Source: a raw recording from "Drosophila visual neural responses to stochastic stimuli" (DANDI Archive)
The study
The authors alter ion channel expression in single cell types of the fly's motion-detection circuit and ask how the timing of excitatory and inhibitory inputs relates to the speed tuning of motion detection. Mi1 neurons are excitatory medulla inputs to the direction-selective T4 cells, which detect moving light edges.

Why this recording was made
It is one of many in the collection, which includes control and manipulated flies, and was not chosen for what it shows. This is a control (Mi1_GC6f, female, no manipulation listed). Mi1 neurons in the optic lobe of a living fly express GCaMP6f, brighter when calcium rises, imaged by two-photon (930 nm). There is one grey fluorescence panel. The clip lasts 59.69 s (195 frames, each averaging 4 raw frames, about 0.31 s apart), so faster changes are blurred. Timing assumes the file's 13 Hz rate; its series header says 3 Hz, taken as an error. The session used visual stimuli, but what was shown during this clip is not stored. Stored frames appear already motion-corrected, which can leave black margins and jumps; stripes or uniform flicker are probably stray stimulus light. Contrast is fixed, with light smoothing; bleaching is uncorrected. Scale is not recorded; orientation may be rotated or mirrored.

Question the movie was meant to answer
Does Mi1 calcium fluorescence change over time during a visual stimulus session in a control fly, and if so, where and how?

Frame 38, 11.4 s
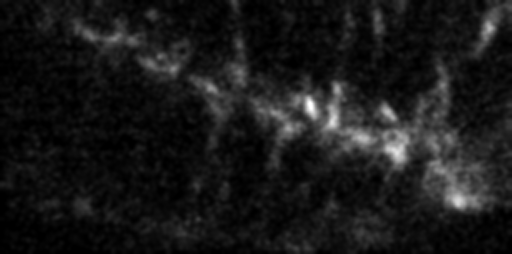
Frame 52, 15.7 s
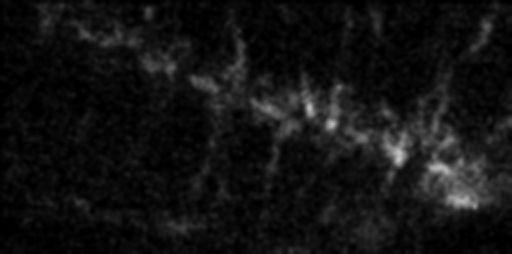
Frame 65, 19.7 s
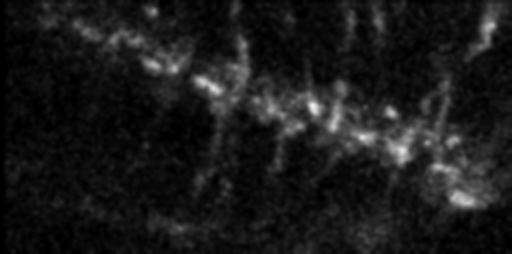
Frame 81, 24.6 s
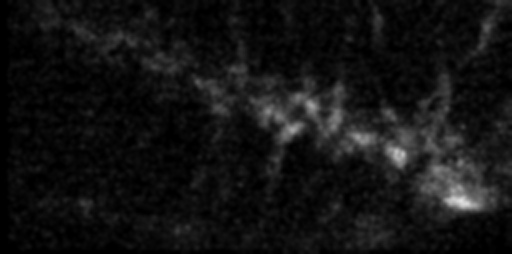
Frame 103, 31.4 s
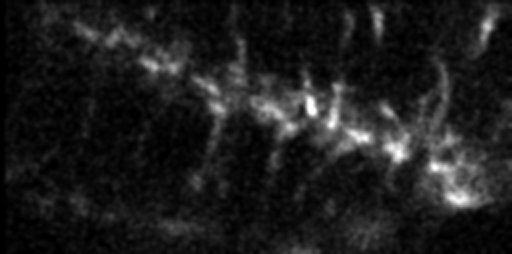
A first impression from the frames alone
Abrupt layer-wide brightenings recur with almost clock-like spacing, separate from the slower wave. Notes and frames place sudden shared gains or peaks at about 11.1, 21.2, 31.4, 41.5 and 51.4 s, so the gaps are about 10.1, 10.2, 10.1 and 9.9 s. Far arbors, bright-end varicosities and neurites all take part within one or two time steps, unlike the slow far-first drift around them. This suggests two components: a sharp common event and a graded sequence between columns. Such regularity is easier to explain by a stimulus or instrument cycle than by spontaneous Mi1 activity (inference). The summary says a similar period appears in other flies, including knockdowns. If a light step drives it, ON depolarisation would open voltage-gated calcium channels together in all stimulated columns. The absolute period depends on the assumed 13 Hz; at the header's 3 Hz it would be about 44 s.

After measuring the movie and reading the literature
Fly visual neurons follow a ten-second cycle
Mi1 neurons in this fly brighten and dim about every ten seconds, and a similar cycle is seen in the five other flies opened; a repeating display is the likely but untested cause, and most of the sudden jumps need no separate event.

Mi1 neurons report local brightness to the fly's motion detectors. The first reader saw sudden layer-wide brightenings about every ten seconds and proposed a sharp common event separate from a slower wave.

First, the limits. No stimulus log, dark recording or calcium-insensitive marker exists here, so the visual cause is inferred. The clip holds fewer than six cycles at 0.31 s sampling; averaging blurs onsets but cannot create the cycle.

The regularity is real. The main layer repeats at about 10.3 s, beyond autocorrelated noise and absent from its background. All five other flies opened, three controls and one each of two knockdowns, have a best pixel-wise period of 10.0-10.1 s. One control, rec_15982807, is irregular and its spatial phases do not repeat between clip halves. In the main movie the far arbors lead the bright end in five of five cycles, by about 3.3 s. Spatial phase patterns repeat clearly in four of six movies. This is hard for a laser cycle or bulk movement to produce; a frame-rate aliasing test gave no support. Against a purely neural reading, background carries a weak ten-second component in four of the five other movies, mostly in phase with tissue, which haze or common light could explain.

The separate sharp event holds up less well. Three of five named steps are large (11.1, 31.4, 41.5 s); 21.2 and 51.4 s are not. Of the eight largest rises found blindly, only three are at named times, and phase-locking is not significant (p=0.08, 0.06). The rise at 8.9 s, off the comb, also recruits all eleven layer segments. The named comb does beat 97% of shifted combs, though it was chosen by eye. With the slow waveform removed, locking goes in the main movie and is absent in four of five others; rec_15982902 keeps some. The economical reading is one driven waveform with a fast onset, shifted along the layer, plus irregular shared flicker.

The source paper could not be opened; its record gives no timing. The nearest paper opened, PMC13211874, shows Mi1 GCaMP6f responses to 5 s ON and 5 s OFF flashes, a 10 s epoch, with a transient and plateau. A uniform flash would not give the regional lag, so a moving or patterned display is at least as likely. Nothing mechanistic is left as new. The stimulus file and raw-rate onsets per column would settle it.

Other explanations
1. Two components, sharp common event plus graded sequence (~15-20%). For: named comb beats 97% of shifts; rec_15982902 keeps locked residual steps. Against: 2 of 5 events are not large; off-comb steps recruit 11 of 11 segments; residual steps unlocked in 5 of 6 movies with any number of harmonics tried.
2. Laser, detector, stray light or aliasing (~5%). For: weak background 10 s in 4 of 5 other movies. Aliasing of display flicker near the 13 Hz frame rate would give one phase turn per frame height; test run: coherence for that slope is no better than zero slope in 6 of 6 (main 0.78 against 0.80). Against: no background peak in the main movie; stable lags between regions.
3. Focus or brain motion (~6%). For: image similarity to the mean tracks brightness in the main movie (r=0.68), though dim frames give this too. Against: small in-plane shifts, stable regional lags. Axial motion is not testable.
4. Spontaneous oscillation (~9%). Not testable without darkness. PMC7485980 filters slow oscillations near 0.04 Hz, a different frequency. Against: similar period in 6 of 6 flies.
5. Chance: rejected for tissue.

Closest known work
Nearest: PMC13211874 (opened, passages): GCaMP6f in Mi1 under two-photon; full-field flashes of 5 s ON and 5 s OFF, a 10 s epoch, give a transient rise, a sustained plateau and a return to baseline at light offset. Same: cell type, indicator, 10 s repeat, plateau. Differs: another study; the flash is uniform, whereas here regions lag one another. A parallel, not proof of the same stimulus. Left as new: nothing about mechanism; only that this archive clip carries the cycle with a regional lag.
PMC8891015 (opened, passages): Mi1 voltage follows luminance with a receptive field; no 10 s cycle in the passages read.
PMC8371135 (opened, passages): T5 inputs, full-field flashes and receptive fields; no Mi1 cycle in the passages read.
PMC7485980 (opened, passages): L2 flashes; oscillations near 0.04 Hz filtered out.
PMC7003801 (tried from memory, not open): not used as evidence.

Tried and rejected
Layer-mean periodograms missed two movies (best 6.8 and 25-26 s); pixel-wise fits gave 10 s there. Duplicate frames and in-plane motion rejected, saturation negligible. Frozen-noise repeat of fast structure: lagged correlations after high-pass have modest peaks at 9.5-10.8 s in five movies and 8.9-9.2 s in rec_15982807, not separable from the slow waveform. Row-aliasing slope tested and not supported. A check failed on syntax.
Averaging and excerpting: 4-frame averaging (0.31 s) blurs onsets and can turn a fast ramp into a step, but cannot by itself create a 10 s cycle; the 59.7 s excerpt limits the count to under six cycles; motion correction and display contrast are not periodic. Averaging of alternating phases across regions is what hid the cycle in layer means.

